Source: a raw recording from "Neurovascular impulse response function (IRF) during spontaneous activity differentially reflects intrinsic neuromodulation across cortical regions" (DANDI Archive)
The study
The authors image dorsal cortex in awake, head-fixed mice during spontaneous activity, tracking pupil, whisking and body movement, to relate neuronal activity, neuromodulator release and haemodynamics.

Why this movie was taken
One of many resting-state recordings, not chosen for its content, so it may be uneventful. Female Thy1-jRGECO1a mouse Thy1_301, implanted cannula, window over one hemisphere, anterior up (possibly rotated or mirrored). Three panels show the same field: left, neuronal calcium (jRGECO1a); middle, norepinephrine (GRAB-NE); right, total haemoglobin (blood volume, from reflectance). Brighter is more, darker less, relative to each pixel's clip median, so absolute levels are lost; contrast is set separately per panel. Single cells are not resolved. 181 frames, 0.3 s apart, 0-54 s; norepinephrine and haemoglobin were sampled every 0.6 s, with interpolated frames between. Fluorescence was corrected for haemoglobin absorption, but vessel artefacts can remain; motion and bleaching were not corrected. No spatial scale. No stimulus; pupil was 16-26% of eye diameter, widest around 22-28 s; body movement stayed near 0.8-0.9 mV and whisking fluctuated.

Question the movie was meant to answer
How do spontaneous neuronal calcium, norepinephrine and blood volume vary over time and across cortex, and does the relation between calcium and blood volume depend on neuromodulation?

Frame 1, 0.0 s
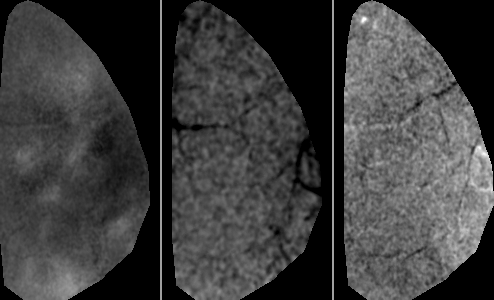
Across this hemisphere, excitatory pyramidal neurons, the main cells expressing Thy1-driven jRGECO1a, fire in shifting regional assemblies, and their pooled calcium signal includes dendrites and axons near the surface. Locus coeruleus axons release norepinephrine diffusely through the same tissue, and GRAB-NE reports it outside the cells. Active neurons and astrocytes normally signal arterioles to dilate, so blood volume tends to follow calcium by about a second or two. Norepinephrine can modify this by changing neuronal excitability and by constricting vessels through adrenergic receptors. The recording asks whether calcium alone predicts blood volume, or whether the arousal state changes that relation.

At this moment cortical activity is patchy rather than globally synchronous: calcium is modestly raised in a frontolateral area, in small medial foci and at the posterior margin, while a lateral territory, probably somatosensory cortex, is relatively quiet. Norepinephrine is fairly even and low on its scale, with no regional release evident; its dark branching lines follow vessels and probably reflect imperfect haemoglobin correction. Blood volume is also broadly even, slightly higher laterally, and does not mirror the calcium patches. Given the vascular delay, that mismatch in one frame cannot show uncoupling.

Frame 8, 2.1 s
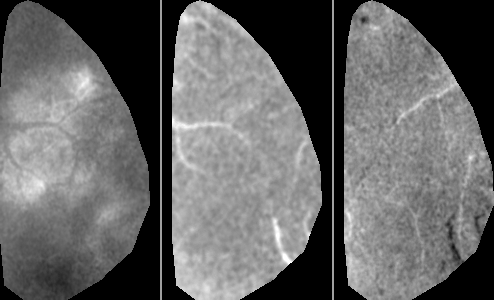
Pyramidal activity moves between cortical territories within a fraction of a second. A medial assembly lights up at 0.6 s together with a lateral focus, probably in somatosensory cortex. The lateral focus is still active at 1.5 s, when the medial signal has fallen. Frontolateral cortex then rises from 1.8 s, and the medial assembly is active again by 2.1 s, while posterior cortex, active at 0.6-0.9 s, is now low. Recurrent and long-range cortical connections probably recruit these groups.

Branching lateral vessels, probably arterial, gain signal by 0.6 s, are strongest near 1.2 s and largely fade by 2.1 s. This begins with the lateral calcium rise rather than after it, so that rise is unlikely to have triggered it; pulsation sampled too slowly may contribute.

GRAB-NE rises, dips and rises again across the whole field, by 1.5-2.5% at each 0.6 s sample, and its vessels switch from dark to bright. Blood volume climbs more smoothly to its 1.2 s peak, so the two are neither consistently matched nor opposed. Reversal at every sample suggests pulsation, breathing or brain motion caught too slowly, with some haemoglobin residue along vessels, rather than repeated norepinephrine release and clearance.

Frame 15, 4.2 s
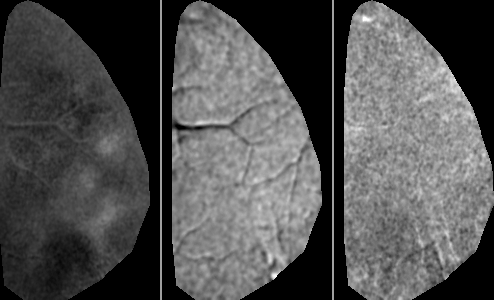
Pyramidal activity passes from medial cortex to lateral and posterior territories and then subsides. The medial assembly peaks at 2.4 s and fades within about 0.6 s; by 3.0 s the strongest activity is lateral, probably in somatosensory cortex, with a separate posterior focus. At 3.6 s a band links lateral to posterior cortex, possibly visual, while medial cortex is quiet. The separate posterior focus suggests recruitment through long-range or thalamic inputs rather than simple spread. By 4.2 s calcium is low almost everywhere, lowest posteriorly, perhaps a brief collective down-state, with weak lateral foci remaining.

Posterior blood volume falls, is lowest around 3.0 s and largely recovers by 4.2 s. That fits a delayed response to the posterior calcium low at 2.1 s and the later rise, but one cycle cannot establish coupling. The strong medial burst has no clear local blood-volume counterpart yet.

GRAB-NE shows no sustained tissue-wide rise. Its vessels turn dark, one with a bright edge, suggesting haemoglobin residue plus slight brain motion.

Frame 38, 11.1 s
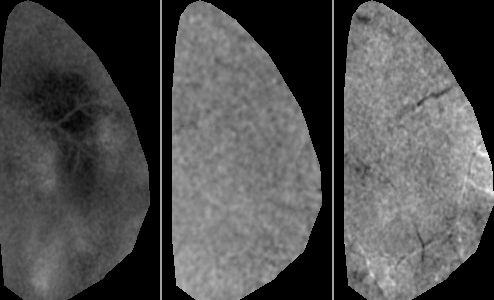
Lateral cortex, probably somatosensory, switches between strong firing and collective silence. Its pyramidal cells burst at 4.5-4.8 s, are the quietest in the hemisphere at 5.4 s, form a broad lateral and frontolateral band at 6.6 s, and are low again by 7.8 s, when activity lies in a mediocentral focus and along the posterolateral margin. Posterior cortex alternates faster: active at 6.3-6.9 s, silent at 7.5 s, silent again at 8.7 s and firing strongly at 9.0-9.3 s. Such swings resemble local up and down states, with recurrent excitation recruiting a network and adaptation or inhibition probably ending it. Frontolateral cortex is silent again at 10.8-11.1 s.

Blood volume dips broadly at 5.4 s, plausibly following the calcium low at 4.2 s. Within these swings regional differences follow firing by about a second: posterior blood volume stands highest at 10.2 s, after the posterior burst, and frontolateral blood volume is relatively high at 7.8 s, after its burst, then low at 9.0 s, after its silence. This fits delayed local dilation.

GRAB-NE shows no sustained or regional change, so these switches need no matching norepinephrine surge. Vessel edges shared with haemoglobin at 5.4 and 7.8 s suggest motion; interpolation smooths some later frames.

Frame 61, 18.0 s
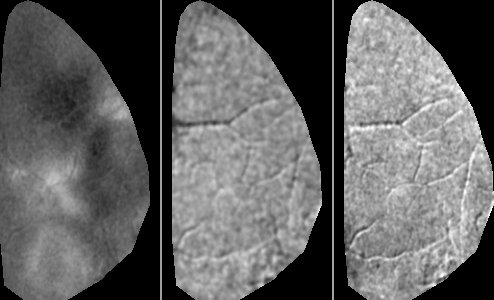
Pyramidal activity first recruits most of the hemisphere and then keeps moving between regional networks. At 11.4 s lateral, posteromedial and posterior cortex fire together, ending the frontolateral silence within one frame. A frontolateral assembly remains active at 12.0-12.6 s while posterior cortex falls silent. Posterior foci follow at 13.5-14.4 s, possibly linked visual areas. After a broad lull, posterior cortex is deeply silent at 15.9 s beside an active frontolateral patch, and a narrow oblique lateral strip, perhaps part of the whisker map, fires at 16.8 s. The mediocentral network fires as a unit at 17.4 s, followed by posterior cortex at 17.7 s; by 18.0 s frontocentral cortex is quiet.

Blood volume falls at 13.2 s, most in posterior cortex and least frontolaterally, matching the calcium pattern about a second earlier. Its rise at 16.8 s is likewise weighted towards frontolateral cortex and away from posterior cortex, as calcium was at 15.9 s. Local coupling therefore shapes the map, while vasomotion or systemic changes probably drive the window-wide swing.

GRAB-NE brightens at 13.2 s as haemoglobin falls but at 18.0 s as haemoglobin rises, so simple inverse contamination does not explain it, and norepinephrine release remains unproven. Vessel edges at 16.2-18.0 s mark brain motion.

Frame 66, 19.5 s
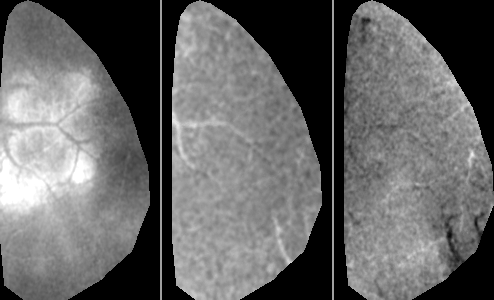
A large mediocentral pyramidal population suddenly fires together, in the strongest event so far, on the territory that fired more weakly at 17.4 s. Before it, the mediocentral assembly fades while posterior cortex is active at 18.3-18.6 s and a lateral focus, probably somatosensory, peaks at 18.6 s. By 19.2 s most of the cortex is quiet, with only a weak frontocentral patch rising. Within one frame, calcium then surges from frontocentral to medial cortex, strongest at its posteromedial edge and in a small lateral group, around a less active core. Frontal-pole, lateral and posterior cortex join little. Surface vessels stay dark against the surge, which places it in the tissue. Synchronous rebound from the lull, or a sensorimotor or thalamic volley, could explain it.

Blood volume falls back from its 18.0 s peak by 18.6 s and then stays near its usual level, too early to reflect this burst; the coming seconds will test coupling.

GRAB-NE shows no matching surge. It dips with haemoglobin at 18.6 s and recovers by 19.2 s, too quickly for norepinephrine clearance and renewed release to be a likely cause.

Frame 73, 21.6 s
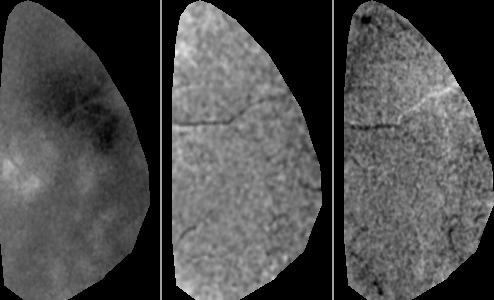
The large mediocentral assembly stops firing almost as abruptly as it started. Its calcium nearly halves by 19.8 s and is mostly gone by 20.1 s, holding up best posteromedially. Indicator decay blurs the end, so spiking probably stopped earlier, ended by adaptation or inhibition. Activity then reorganises: a lateral strip and nearby patches, perhaps in somatosensory cortex, fire at 21.0 s while a round posterior territory, possibly visual, is silent. By 21.6 s frontolateral cortex has fallen silent and the posteromedial group is weakly active again, suggesting it is readily re-recruited.

Blood volume is modestly higher in posterior cortex at 19.8 s, plausibly following the posterior firing at 18.3-18.6 s. Mediocentral blood volume then rises about 0.25 uM above its pre-burst level relative to the rest of the window at 20.4-21.0 s, 0.9-1.5 s after the burst, and loses this by 21.6 s. The timing fits delayed dilation, but one change this small is close to background fluctuation.

GRAB-NE jumps in a single sample at 21.0 s, most at the frontal pole, and is back near baseline over most of the window by 21.6 s, leaving only a weak frontal excess. Early norepinephrine release is possible but unproven, because equally brief jumps occurred at 0.6 and 6.0 s.

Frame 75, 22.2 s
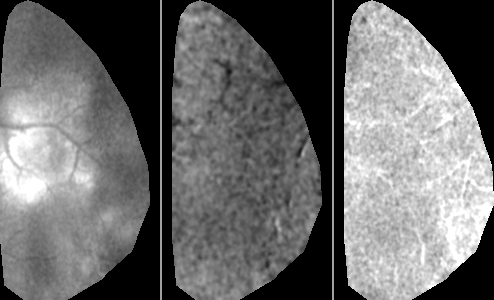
The mediocentral assembly fires again in the same pattern as 2.7 s earlier, so it is probably a fixed, strongly interconnected network, likely sensorimotor, that one trigger can recruit whole. At 21.9 s only small posteromedial foci and a spot beside them are active, while a posterior territory falls silent and a posterolateral patch rises. By 22.2 s calcium surges through the frontocentral and medial groups, strongest posteromedially, with the same lateral satellite and less active core. The lingering posteromedial foci may have seeded it, but sampling is too slow to show spread, and a shared thalamic volley or small movement is equally possible.

Blood volume rises across the whole window, most in posterolateral tissue and vessels. It coincides with the burst and does not share its map, so systemic or arousal-related change is likelier than local coupling.

GRAB-NE falls as haemoglobin rises, weakening the early norepinephrine release suggested at 21.0 s, although pupil widening begins about now.

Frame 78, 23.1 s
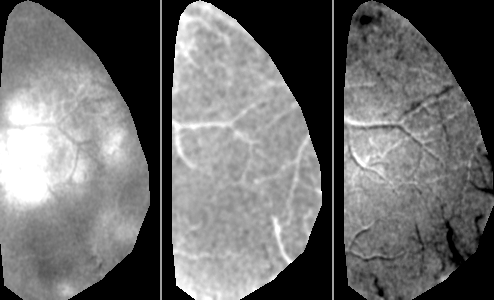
The mediocentral network is recruited again almost immediately, this time more strongly and with lateral partners. Its calcium fades slightly at 22.5 s while a lateral patch briefly falls silent, then surges by 22.8 s, taking in much of the formerly less active core and a frontolateral group; the display saturates here, so the true peak is higher. By 23.1 s the frontolateral activity has weakened, a lateral focus, probably somatosensory, is brighter, and medial firing persists. Rising arousal could sustain this, since posterior cortex joins only weakly.

GRAB-NE jumps across the whole window by about 2% between 22.2 and 22.8 s as the pupil widens, then begins to decline. It is the best candidate so far for diffuse locus coeruleus release and fills medial tissue where blood volume falls little. However, a mutant sensor that should not respond to norepinephrine shows swings as large in another mouse, so size alone does not prove release.

Blood volume drops frontally, posteriorly and in large posterolateral vessels, probably veins, yet medial tissue keeps most of its share, 0.6-0.9 s after the 22.2 s burst. Early local dilation against a window-wide fall, perhaps noradrenergic constriction or venous pressure change, could explain this, though paired vessel edges show that motion contributes.

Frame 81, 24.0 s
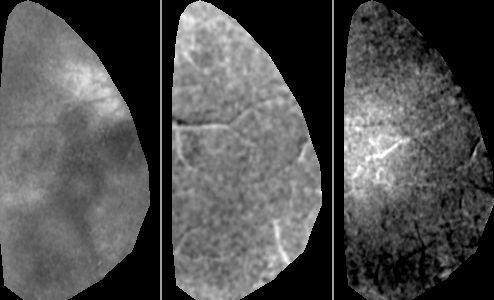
Mediocentral cortex keeps its blood while the rest of the window drains, giving the clearest local neurovascular coupling so far. Blood volume falls by about 2 uM from 22.2 to 24.0 s in lateral and frontolateral cortex and more posteriorly. Over the territory that fired at 22.2-23.4 s it falls much less and partly recovers by 24.0 s, so its excess over the window average grows from none to about 1 uM. Fine branching vessels there brighten at 24.0 s, consistent with arteriolar dilation. The delay of about 1-2 s fits dilator signals from active neurons and astrocytes. The single burst at 19.5 s was followed by only about a quarter of this, so repeated bursts probably summed. The fall elsewhere may reflect noradrenergic constriction, redistribution of flow or a systemic change.

The network first recruits its former core and more lateral cortex, with posterior foci joining at 23.4 s. Calcium halves by 23.7 s except posteromedially, where it persists, and is low by 24.0 s. A frontolateral group is then active beside a silent lateral territory.

GRAB-NE falls broadly by 24.0 s, remaining raised mainly at the frontal pole, even where haemoglobin is also low, so simple inverse contamination cannot explain everything. A brief norepinephrine pulse remains plausible, though unproven.

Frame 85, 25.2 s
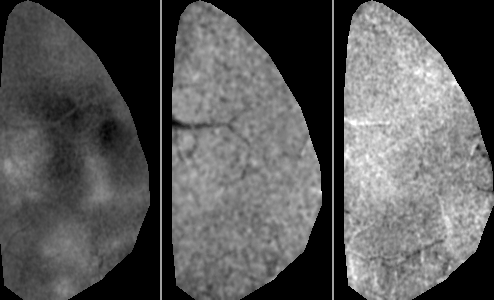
A window-wide refilling ends the localised blood-volume response: mean blood volume jumps by about 1.3 uM between 24.6 and 25.2 s although most of the cortex is firing little. The medial excess meanwhile shrinks from about 1 uM at 24.0 s to half that at 24.6 s and a quarter by 25.2 s, so the response decays rather than spreads. A small frontolateral peak overlies the group active at 24.0 s, a plausible dilator lag of 1.2 s. Posterior cortex also refills despite being silent at 24.3 s, so systemic flow or release from constriction probably dominates the refilling. Fine medial vessels lose their brightness within 0.6 s, fast for arteriolar relaxation. Strong paired edges at 24.6 s mark brain motion, so arteriolar dilation is less certain than the tissue response.

The frontolateral burst largely ends by 24.3 s. The medial network and a frontolateral focus fire at 24.6 s, before a broad lull spares only posteromedial cortex. By 25.2 s lateral and posterior groups join it, while frontocentral cortex stays silent.

GRAB-NE loses its frontal elevation and flattens while the pupil is still wide, suggesting any norepinephrine pulse was brief. Its dark medial vessel, bright in haemoglobin, is probably residual absorption.

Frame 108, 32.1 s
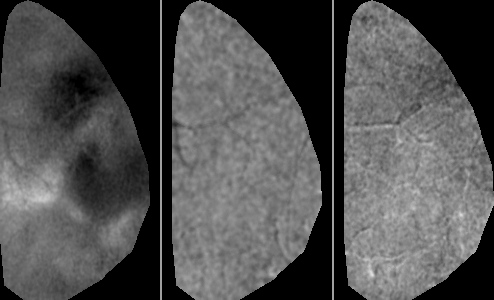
Pyramidal activity passes rapidly between frontolateral and mediocentral networks, then settles into deeper local silences as the pupil passes its widest phase. Frontal and frontolateral groups fire strongly at 26.4 s and are silent by 27.0 s. Lateral and posterior groups are active at 27.6 s and frontolateral cortex again at 27.9 s. The mediocentral network re-fires at 28.5 s with its lateral satellite. After a broad lull at 29.7 s, frontolateral cortex stays silent from 31.2 s, and posteromedial cortex fires strongly at 32.1 s beside silent frontolateral and lateral territories. Falling arousal may favour such contrasting up and down states.

Regional blood volume mostly follows these changes by about a second. Frontolateral blood volume is slightly raised at 27.0 s, after its burst, low at 28.2-28.8 s, after the 27.0 s silence, and low again by 32.1 s, after the longer one; posterior cortex is relatively full at 28.2-30.0 s while it is active. The 28.5 s burst, however, adds no clear medial increase. Paired vessel edges at 26.4-27.0 s indicate motion.

GRAB-NE rises broadly at 29.4-30.0 s and subsides by 30.6 s. Bright frontal vessels over low haemoglobin favour residual absorption, though brief norepinephrine release remains possible.

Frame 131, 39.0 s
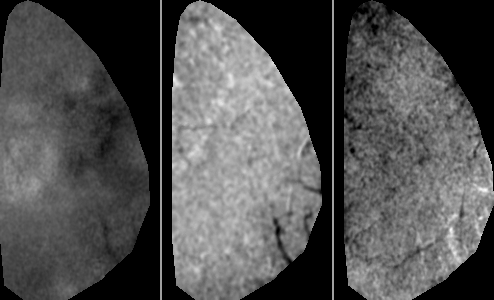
Pyramidal activity shifts repeatedly between the posteromedial network and lateral or frontolateral cortex. The posteromedial burst gives way by 33.3 s to a narrow lateral strip, perhaps whisker cortex, then to a broad lull at 34.5 s. The strip fires again at 35.4 s while posterior cortex falls silent. Medial cortex bursts at 36.0 s, persisting posteromedially at 36.6 s, frontolateral cortex fires at 37.2 s, and a compact lateral-margin group fires strongest at 38.4 s before only a weaker mediocentral group remains at 39.0 s. Competing inhibition or shifting thalamic drive could produce this.

Blood volume surges everywhere at 34.8 s despite that lull, and again at 36.6 s, then drops by 37.8 s, suggesting systemic swings or vasomotion. Local coupling rides on top: frontolateral cortex is blood-poor at 33.0 s after its silence, medial cortex is relatively full at 36.6-37.2 s after its burst, and the 37.8 s fall is deepest posteriorly, about a second after posterior silence.

GRAB-NE is lowest at 35.4 s, rebounds across the window by 36.0 s and rises again at 39.0 s. The 37.8 s fall in blood volume begins without a matching rise, so noradrenergic constriction probably did not start it. Lateral vessels dark in GRAB-NE but bright in haemoglobin still indicate residual absorption.

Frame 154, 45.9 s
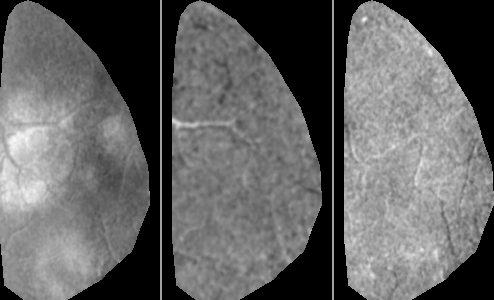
The mediocentral network fires as a unit again by 45.9 s, with its core now strongly active. The small lateral satellite that accompanied it at 19.5, 22.2 and 28.5 s does not join; the lateral focus present lies farther toward the lateral margin. Its recurrence across different pupil phases supports a stable, recurrently connected circuit with variable partners, although a shared thalamic volley or movement could also recruit it. Beforehand, posteromedial cortex bursts at 39.3 s, lateral foci are active beside silent posterior cortex at 40.2 s, and strong lateral bursts, probably somatosensory, come at 42.3-42.6 and 44.1 s. Frontolateral and lateral cortex fall silent between them at 43.2-43.5 s, fitting post-burst inhibition or adaptation. Posterior cortex then bursts at 45.0-45.3 s and remains active.

Blood volume rises by 41.4 s, least posteriorly after that region's quiet, then drops everywhere at 42.6 s. Higher centrolateral blood volume at 43.2-44.4 s fits delayed dilation after the lateral burst. The broad rise at 45.6 s precedes the mediocentral burst, so that burst cannot cause it; it is probably systemic or vasomotor.

GRAB-NE is near or below its usual level at 45.9 s, so this ensemble needs no concurrent norepinephrine surge. Medial vessels switching polarity show that residual absorption or motion remains.

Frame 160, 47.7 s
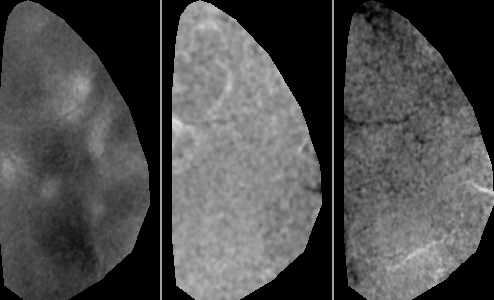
The mediocentral network disengages within about 0.6 s, and activity passes to lateral and posterior cortex. Its pyramidal cells retain only a medial core at 46.2 s; by 46.5 s a compact lateral group, perhaps whisker cortex, and a posterior patch, possibly visual, fire instead. Frontolateral strips join at 46.8 s while the former mediocentral territory is silent, fitting post-burst adaptation or inhibition. The posterior group outlasts them to 47.4 s, then much of its territory falls silent by 47.7 s as a frontolateral focus rebounds from quiet.

Blood volume falls progressively, most in frontal cortex, but is relatively spared posteriorly. That fits delayed dilation after the posterior firing. Mediocentral tissue also stands about 0.25 uM above the window average at 46.8 s, 0.9 s after its burst, but loses this by 47.4 s; so small and brief a change fits local coupling without proving it.

GRAB-NE climbs across the window from 46.2 s to a peak near 47.4 s, including posterior cortex where haemoglobin falls least, and is already falling by 47.7 s. Diffuse norepinephrine release is possible, but jumps of this size and brevity occurred repeatedly before. Constriction could contribute to the frontal blood-volume loss, while mismatched medial and lateral vessels leave residual absorption or motion as contributors.

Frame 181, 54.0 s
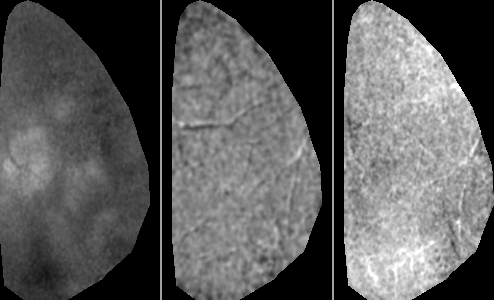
Blood volume again follows local pyramidal firing by about a second, beneath large systemic or vasomotor swings. The mediocentral network fires briefly at 48.3 s, without a clear medial blood-volume increase afterwards. Posterior cortex, possibly visual, fires at 48.6-48.9 s beside a silent centrolateral territory; after whole-window refilling at 48.6 s, blood volume is lowest centrally at 49.8 s. Most of the cortex then falls silent at 50.1-50.4 s, deepest frontolaterally, and frontolateral tissue is blood-poor at 51.0 s. A mediocentral-to-lateral band fires at 51.9 s, amid lateral firing from 51.6 s, and lateral tissue and branching vessels fill by 52.2-52.8 s. Frontolateral firing at 52.8 s precedes high blood volume there at 54.0 s. These matches fit neurovascular coupling, though strong paired vessel edges at 51.0 s indicate motion. By 54.0 s the mediocentral network fires again, too late to test its response; silent posterior cortex is still full, plausibly after firing at 53.1 s.

GRAB-NE drops by 48.6 s as haemoglobin surges, which weakens the case for norepinephrine release at 47.4 s. It then changes little until a brief dip at 53.4 s, despite deep blood-volume swings, so this recording leaves neuromodulation of coupling unresolved.

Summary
In this hemisphere, pyramidal assemblies fire and fall silent within fractions of a second. Active neurons and astrocytes are known to dilate arterioles, while locus coeruleus norepinephrine can alter excitability and constrict vessels. Here, activity shifted between frontolateral, lateral, posterior and mediocentral cortex from 0 s, with deep local silences, such as posterior cortex at 15.9 s and frontolateral cortex at 27.0 and 31.2-32.7 s. A mediocentral network fired repeatedly, at 2.1-2.4, 17.4, 19.5 and 22.2 s, most strongly at 22.8-23.4 s near peak pupil width, and again at 24.6, 28.5, 36.0, 45.9, 48.3 and weakly 54.0 s.

Blood volume swung across the whole window, probably through vasomotor or systemic changes. Beneath these swings, regional blood volume followed regional calcium by about 1 s throughout, most visibly in mediocentral cortex at 23.1-24.6 s. GRAB-NE made its largest rise at 22.8 s as the pupil widened and then declined. Norepinephrine release is plausible, but a mutant sensor that should not respond to it swings as much in another mouse, so this movie alone cannot show it.

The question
The movie answers this partly. Calcium varies quickly and regionally (18.0, 23.1, 32.1 s), whereas blood volume and especially GRAB-NE vary more as a whole: the shared window-wide signal carries about 57% and 71% of their variance, against 50% for calcium.

Local coupling is clear in the regional pattern. Once the window-wide swing is removed, blood volume follows calcium best at 0.9-1.2 s (correlation 0.39, against less than 0.06 expected by chance). This holds in every 6 s stretch, persists without the strong 22-24 s episode, and recurs in two other recordings of this mouse. Calcium still explains only a modest share, and single bursts are not always followed by a visible increase. Window-wide blood volume does not follow window-wide calcium at any delay up to 3 s. In awake mouse visual cortex too, blood-volume signals split into a local part and a global part that tracks the pupil [PMC4922613].

Whether neuromodulation changes the relation is not answered. The blood-volume pattern at 22-26 s was about 1.5 times what the rest of the clip predicts from calcium, but the calcium display saturates then, motion is present, and there is only one such episode. Window-wide GRAB-NE rises and falls with window-wide calcium, almost without delay, which could mean shared arousal or optical and haemodynamic crosstalk.

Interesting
1. The mediocentral network repeatedly fires almost as a unit, with variable partners: a lateral satellite joins at 19.5, 22.2 and 28.5 s but not at 45.9 s, and a core that is less active at 19.5 and 22.2 s joins fully at 22.8 and 45.9 s. This could be a recurrently connected sensorimotor ensemble with graded recruitment. Recurrence is fairly certain, the mechanism is not. Atlas registration, faster imaging and thalamic or local silencing would test it.

2. Posteromedial cortex outlasts the rest of the network (19.8 and most clearly 23.7 s) and can fire without it (32.1, 39.3 s). It may be a trigger zone or simply have stronger input or slower-decaying signal. Confidence is low to moderate. Many aligned bursts and focal optogenetic stimulation or inhibition would distinguish these.

3. The burst train at 22.2-23.4 s was followed by about 1 uM more medial blood volume than the window average, against about 0.25 uM after the single 19.5 s burst. Summation of roughly linear responses explains much of this; extra gain during arousal is possible but unproven. Confidence is low, given saturation, motion and systemic swings. Single versus repeated optogenetic bursts, with and without adrenergic blockade, would test this.

